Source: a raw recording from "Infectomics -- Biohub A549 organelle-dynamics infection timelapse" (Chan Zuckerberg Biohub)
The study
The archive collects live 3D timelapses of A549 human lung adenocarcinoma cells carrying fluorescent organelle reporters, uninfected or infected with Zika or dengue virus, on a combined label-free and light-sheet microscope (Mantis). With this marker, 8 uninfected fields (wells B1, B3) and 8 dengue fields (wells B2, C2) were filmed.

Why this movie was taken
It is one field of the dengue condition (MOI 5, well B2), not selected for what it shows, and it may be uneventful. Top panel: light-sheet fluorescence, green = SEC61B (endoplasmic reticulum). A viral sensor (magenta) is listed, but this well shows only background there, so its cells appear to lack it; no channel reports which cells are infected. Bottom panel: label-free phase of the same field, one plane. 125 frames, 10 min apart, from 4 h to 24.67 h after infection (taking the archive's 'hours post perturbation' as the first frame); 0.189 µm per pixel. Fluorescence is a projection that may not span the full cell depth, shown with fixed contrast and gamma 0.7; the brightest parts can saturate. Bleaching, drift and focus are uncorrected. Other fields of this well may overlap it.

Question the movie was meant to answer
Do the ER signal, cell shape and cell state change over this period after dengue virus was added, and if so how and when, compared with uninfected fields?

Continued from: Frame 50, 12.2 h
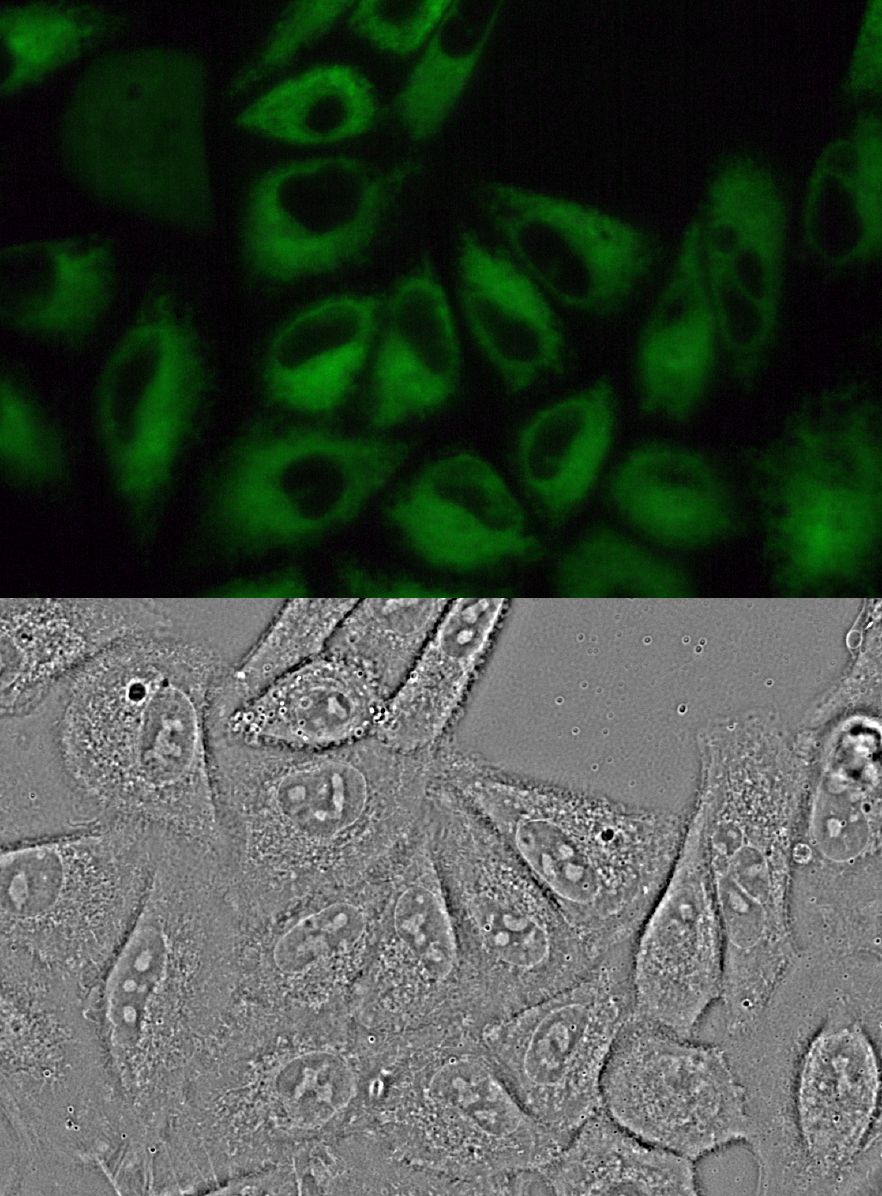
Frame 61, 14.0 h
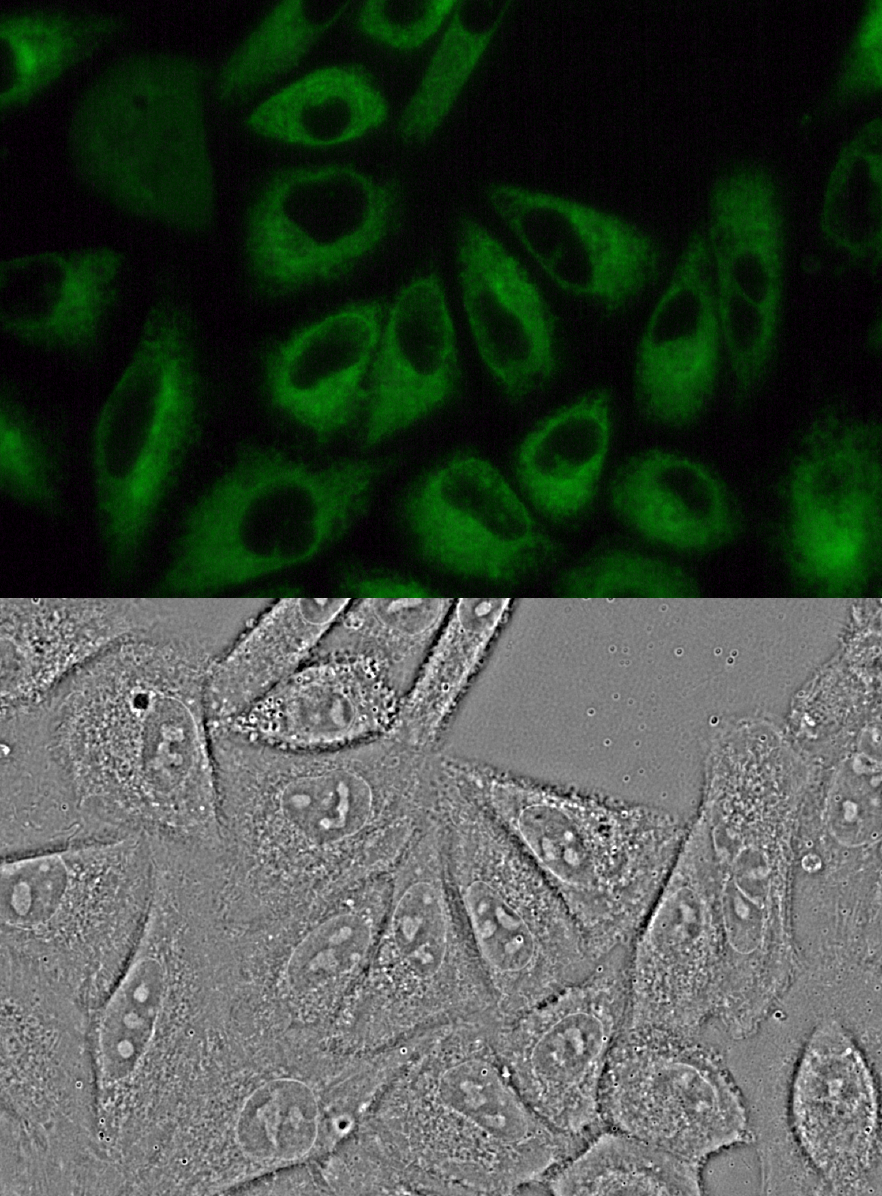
The sheet remains in interphase: no cell has rounded or divided, extending the pause to four hours since the last division at 10.0 h. With so few cells, that could be ordinary timing, and a virus-induced cell-cycle block cannot be inferred.

At the gap, the refractile debris broke into separate bodies by 13.3 h, alongside SEC61B-positive globules, then largely left view. Its neighbour's nucleus is exposed and looks intact, so the debris was probably lying on that cell rather than engulfed by it.

In the triangular gap cell, a large dark body enlarged by 12.5 h, then gave way to smaller ones at 13.0 h. This suggests a vacuole or endolysosome fragmenting, though its identity is unknown.

The two cells that are probably the fourth pair's daughters now show clearer ER-free nuclei, consistent with flattening or a shifted optical section. Tubules and nuclear rims had returned by 12.5 h, supporting defocus at 12.2 h, and no shared ER response points to dengue.

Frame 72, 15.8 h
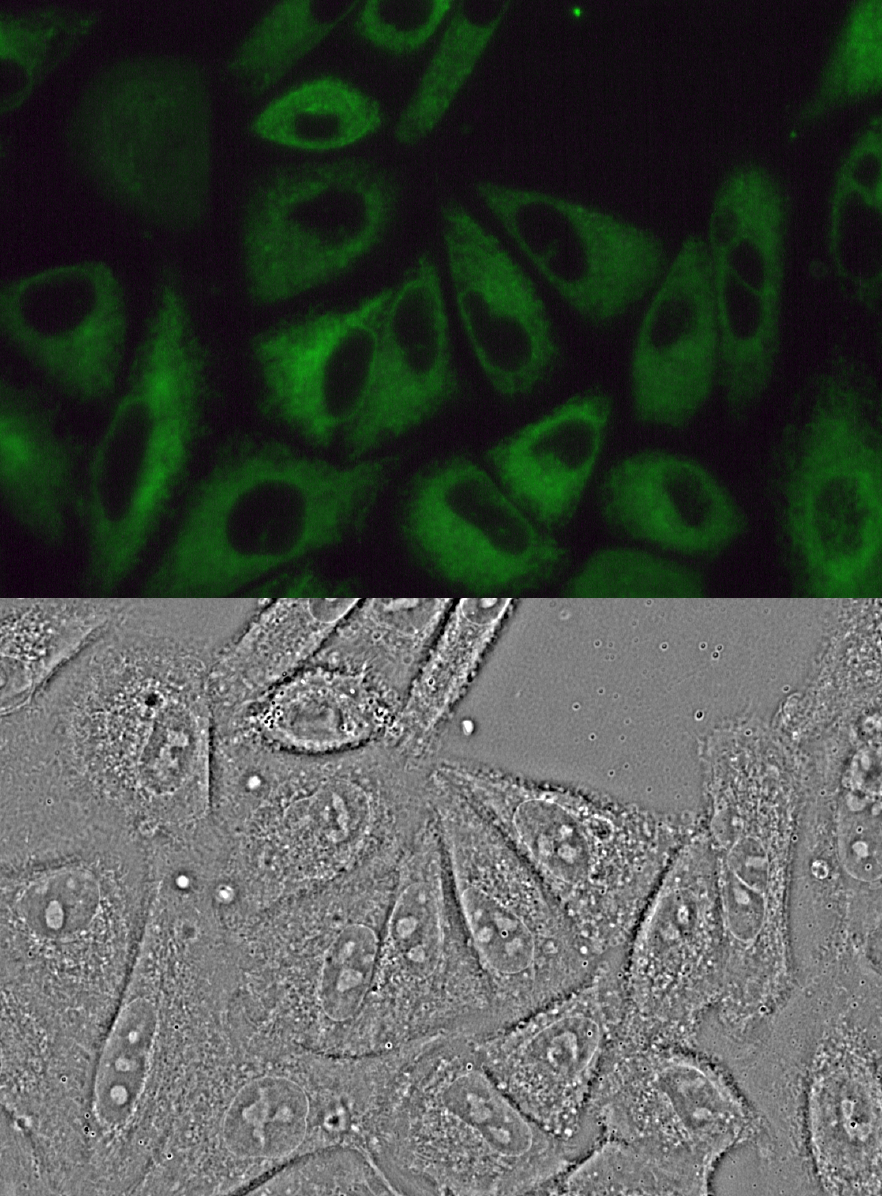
The sheet stays in interphase, now nearly six hours without a division, but its cells are repositioning their nuclei and ER. The central touching pair are not sisters: one is the right-hand daughter of the mid-sheet division, and it has moved against a daughter of the fifth division. Its nucleus swung from strongly tilted at 14.5 h to nearly upright by 15.8 h and came to lie against that neighbour. A bright, lacy ER mass now fills the opposite side. This one-cell polarisation looks like cytoskeletal positioning of nucleus and ER, perhaps linked to migration, rather than ER expansion. The slender cell to its left, its probable sister, has also extended ER into its upper process.

At the gap's far side, refractile bodies again cap the neighbour's nucleus. The SEC61B-bounded clearing beneath them is an upper nuclear compartment that this cell already had when debris lay elsewhere, so it is no evidence of engulfment. Whether the bodies sit on the cell or inside it stays open.

Scattered round, refractile bodies at 15.8 h are probably drifting debris, since no cell here has visibly fragmented. No shared ER response points to dengue.

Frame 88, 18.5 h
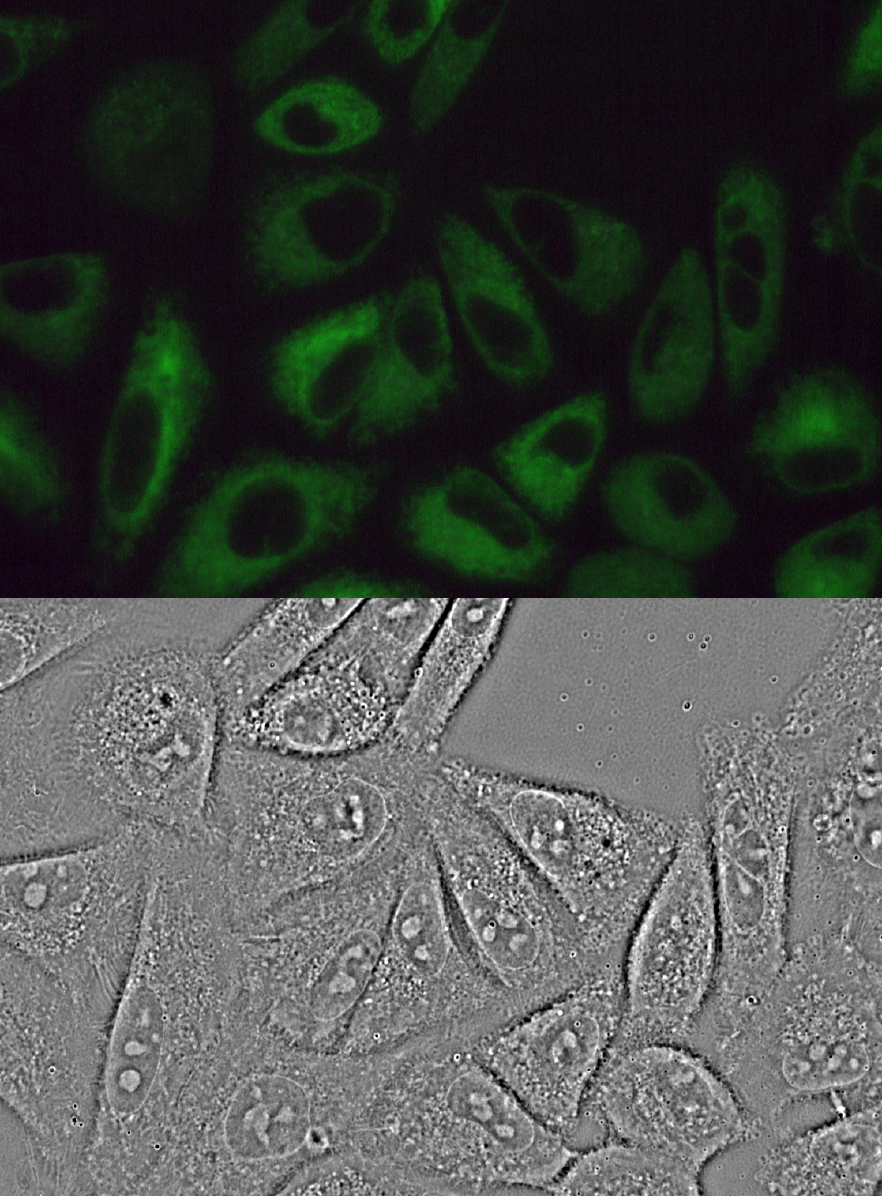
Division has resumed: a cell at the sheet's lower edge completed the seventh mitosis seen here, ending a gap of more than seven hours. Still spread at 16.3 h with its ER around a nucleus, it had contracted by 17.2 h among fine retraction fibres and lost its distinct nuclear clearing, consistent with envelope breakdown. Two daughters lay apart at 17.7 h, the upper one angular and rough-edged. By 18.0 h that daughter had a smooth SEC61B rim around its nucleus, and at 18.5 h nucleoli are clear, so nuclear rebuilding is well advanced. Its ER is concentrated on the side away from its sister, as in the mid-sheet pair. The earlier pause was therefore not a complete cell-cycle block.

In the triangular gap cell, dark bodies again enlarged and then gave way to smaller ones, suggesting recurrent vacuole or endolysosome remodelling.

Elsewhere, ER layout persists. SEC61B signal is slightly dimmer in several cells, more likely from bleaching than ER loss, and nothing specifically indicates dengue.

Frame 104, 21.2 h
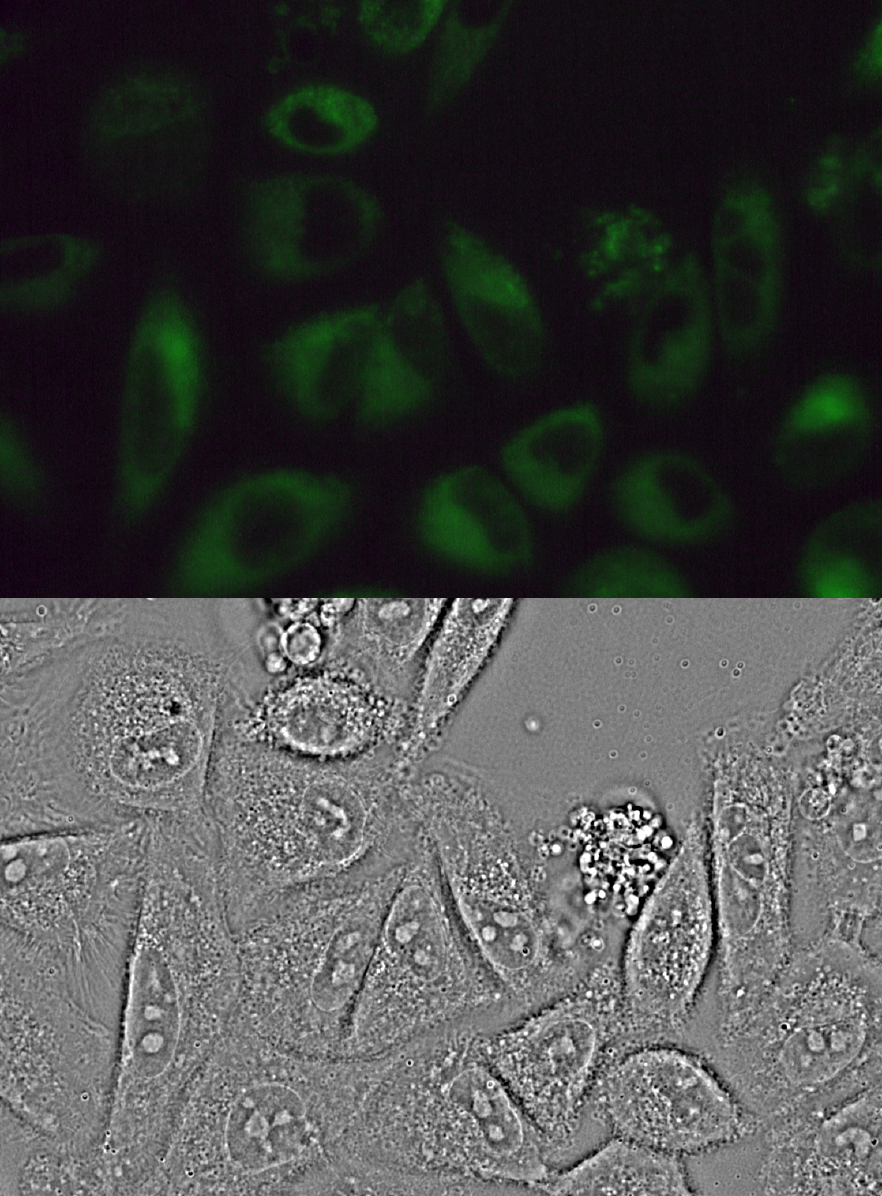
The triangular gap cell, whose vacuole-like bodies had repeatedly enlarged and broken up, has died. It was still spread at 19.7 h, but by 19.8 h it had pulled in around its dark bodies, leaving thin tethers. Within ten minutes, at 20.0 h, it had let go and rounded into a few large refractile blebs, and its SEC61B signal in the imaged depth shrank to thin rims. By 20.5 h it was shedding round bodies, and its ER had become separate globules; a compact cluster remains at 21.2 h. Blebbing without cleavage suggests apoptosis, possibly with late membrane rupture, though no death marker is present. The cell to its left is spreading into the vacated space.

A second cell, at the top edge, probably died just as fast: it was spread at 20.7 h, and by 20.8 h a ballooned, refractile body had replaced it, soon joined by SEC61B-positive fragments.

Two deaths within an hour could reflect dengue cytotoxicity, but infection is unmarked and uninfected fields are needed. Surviving cells keep their nuclei and nucleoli. Their dimmer, blurred ER at 21.2 h is mainly defocus, since phase stays sharp.

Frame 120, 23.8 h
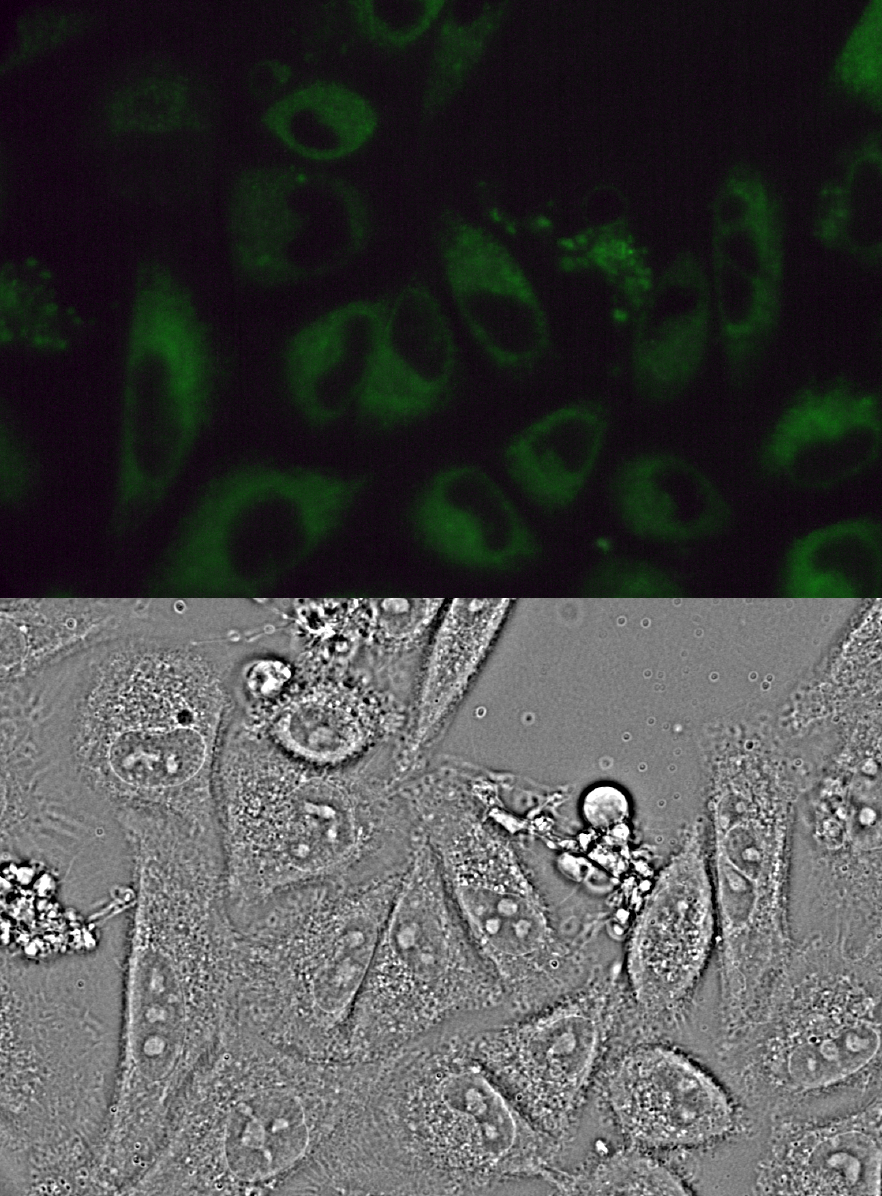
A third cell, at the left edge, has probably died, so loss of cells is now clearer than any ER response. It was still spread at 22.3 h, with a visible nucleus, slightly coarser ER and fine strands along its lower margin. By 22.5 h it had let go and rounded into a refractile body, leaving bare substrate with thin retraction fibres. It was fragmenting by 22.7–23.0 h, and at 23.8 h SEC61B-positive globules mark its broken-up ER. Rounding without cleavage fits apoptosis rather than mitosis, and the abrupt detachment resembles the two deaths at 20–21 h.

The triangular cell's corpse ballooned into smooth spheres that merged into one with a faint SEC61B rim, while its debris was drawn out along the neighbour. The top-edge remnant also swelled, then became smaller and granular by 23.8 h, supporting that cell's death. Such swelling suggests failing membranes, probably secondary necrosis.

Three deaths since about 20 h strengthen the case for late cytotoxicity, but dengue cannot be assigned without uninfected fields. Survivors keep nuclei and nucleoli, and their nuclear rims sharpened by 21.7 h, confirming the earlier defocus. No cell divided.

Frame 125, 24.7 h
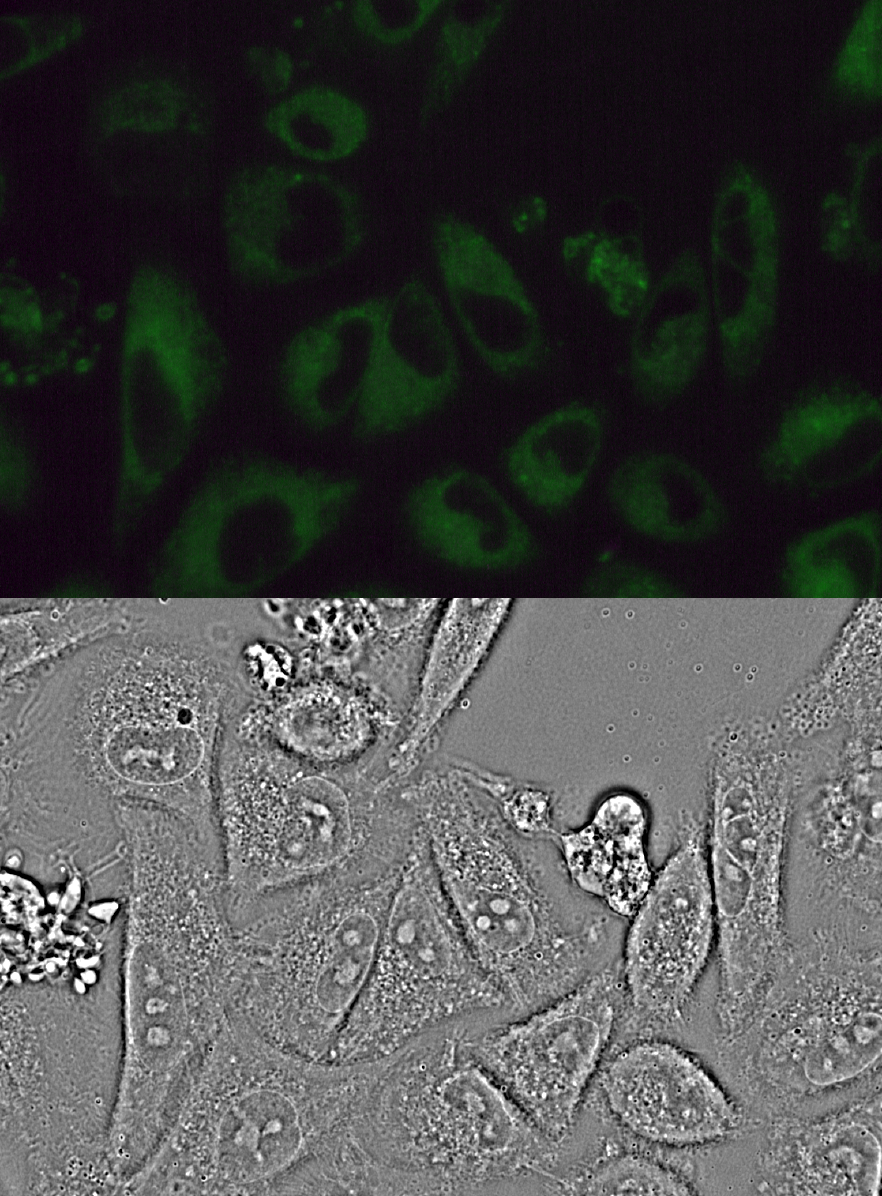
The three late-dying cells keep breaking down, while the survivors hold their organisation. The left-edge corpse is scattering: drawn-out refractile blebs appeared by 24.0 h, and at 24.7 h SEC61B marks separate round globules, probably ER carried into apoptotic bodies. The triangular cell's remains instead condensed. Their strand along the neighbour shortened after 24.2 h into a separate SEC61B-positive clump, and the main mass became compact and smooth-edged beneath its large sphere. Residual tension or membrane collapse could do this; uptake by the neighbour is possible but unproven.

The brief ER loss at 24.3 h was defocus, since phase stayed sharp and nuclear rims returned at 24.5 h. No further cell divided or clearly died.

Overall, cells kept a recognisable ER through seven divisions, the last near 17.7 h. One cell died at 4.2 h and three more probably died from about 20 h. Late cytotoxicity fits, but an infection marker is needed to attribute it to dengue. SEC61B signal inside cells has fallen to about a quarter of its starting level, and uninfected fields fell equally far, so bleaching explains the dimming without ER loss.

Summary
SEC61B marks the ER and nuclear envelope, where dengue is known to translate its proteins and replicate. At 4.0 h the A549 cells formed a spread sheet with perinuclear ER, a lacy periphery and clear nucleoli. One cell beside the gap collapsed into blebs at 4.2 h and never re-spread; it was almost certainly dying. Seven cells divided: six by 10.0 h and one near 17.7 h. Each contracted or rounded, most visibly on probable retraction fibres, while ER membrane closed in around the presumed chromosomes. Where mitotic exit could be followed, ER-bounded nuclei and nucleoli returned, usually within about an hour. Between these phases the sheet stayed in interphase, with cells narrowing, moving and repositioning nuclei and ER. From about 20 h three more cells probably died, each detaching within about ten to twenty minutes, then blebbing and fragmenting its ER into globules. At 24.7 h the survivors still had nuclear rims, nucleoli and recognisable ER, although reporter signal was much dimmer.

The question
The movie answers this partly. Cell state changed: divisions were concentrated before 10.0 h, and three probable deaths came late (about 20.0, 20.8 and 22.5 h). Shape changed with division, crowding and death, without one shared alteration among survivors. SEC61B signal inside cells fell to about 24% of its starting level, but three uninfected fields fell to 23–24%, so this is bleaching, not a dengue effect. Brief blurs (such as 5.5, 6.2, 7.8 and 24.3 h) were defocus and occurred at the same times in uninfected fields. In U2OS cells dengue raised perinuclear ER signal over 20 h (PMC9640912); no such rise relative to uninfected fields was seen here. Death is not unique to dengue: at least one cell also broke up late in each of two uninfected fields, while two other dengue fields showed more (at least three and six corpses). Late cytotoxicity is therefore plausible. It is not demonstrated, because infection is unmarked, cells are few, and all the uninfected fields compared come from one well.

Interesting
1. The triangular gap cell's dark, vacuole-like bodies enlarged and broke up at 12.5–13.0 h and again before 18.5 h; the cell died at about 20 h. This could be endolysosomal stress preceding death, viral or otherwise. The sequence is fairly certain, the cause is not: an uninfected cell also carried large dark bodies for hours before breaking up by 24.7 h. LAMP1, dextran and caspase reporters with viral-antigen staining would test it.

2. A mother with a lobed, subdivided nucleus produced daughters with partitioned nuclei at 10.2 h, which largely opened into single clearings by 12.0 h. Lobes from loosely clustered chromosomes may merge or unfold after mitosis. I am moderately confident; micronuclei remain possible. Chromatin and lamin reporters would distinguish these.

3. Several survivors at 24.7 h have indented nuclei beside ER-rich cytoplasm, and in one followed cell a smoothly convex nucleus at 16 h had become clearly indented by 24.5 h. This could be juxtanuclear organelle crowding or viral ER accumulation; in A549 cells infected with West Nile or Zika virus, replication vesicles and modified ER cluster on one side of the nucleus (PMC13288479). However, indented nuclei existed at 9.0 and 14.0 h, and a rough shape measure showed no late rise in two other dengue fields, so a viral cause is weakly supported. NS3 or dsRNA staining and blinded nuclear-shape scoring against uninfected wells would test it.

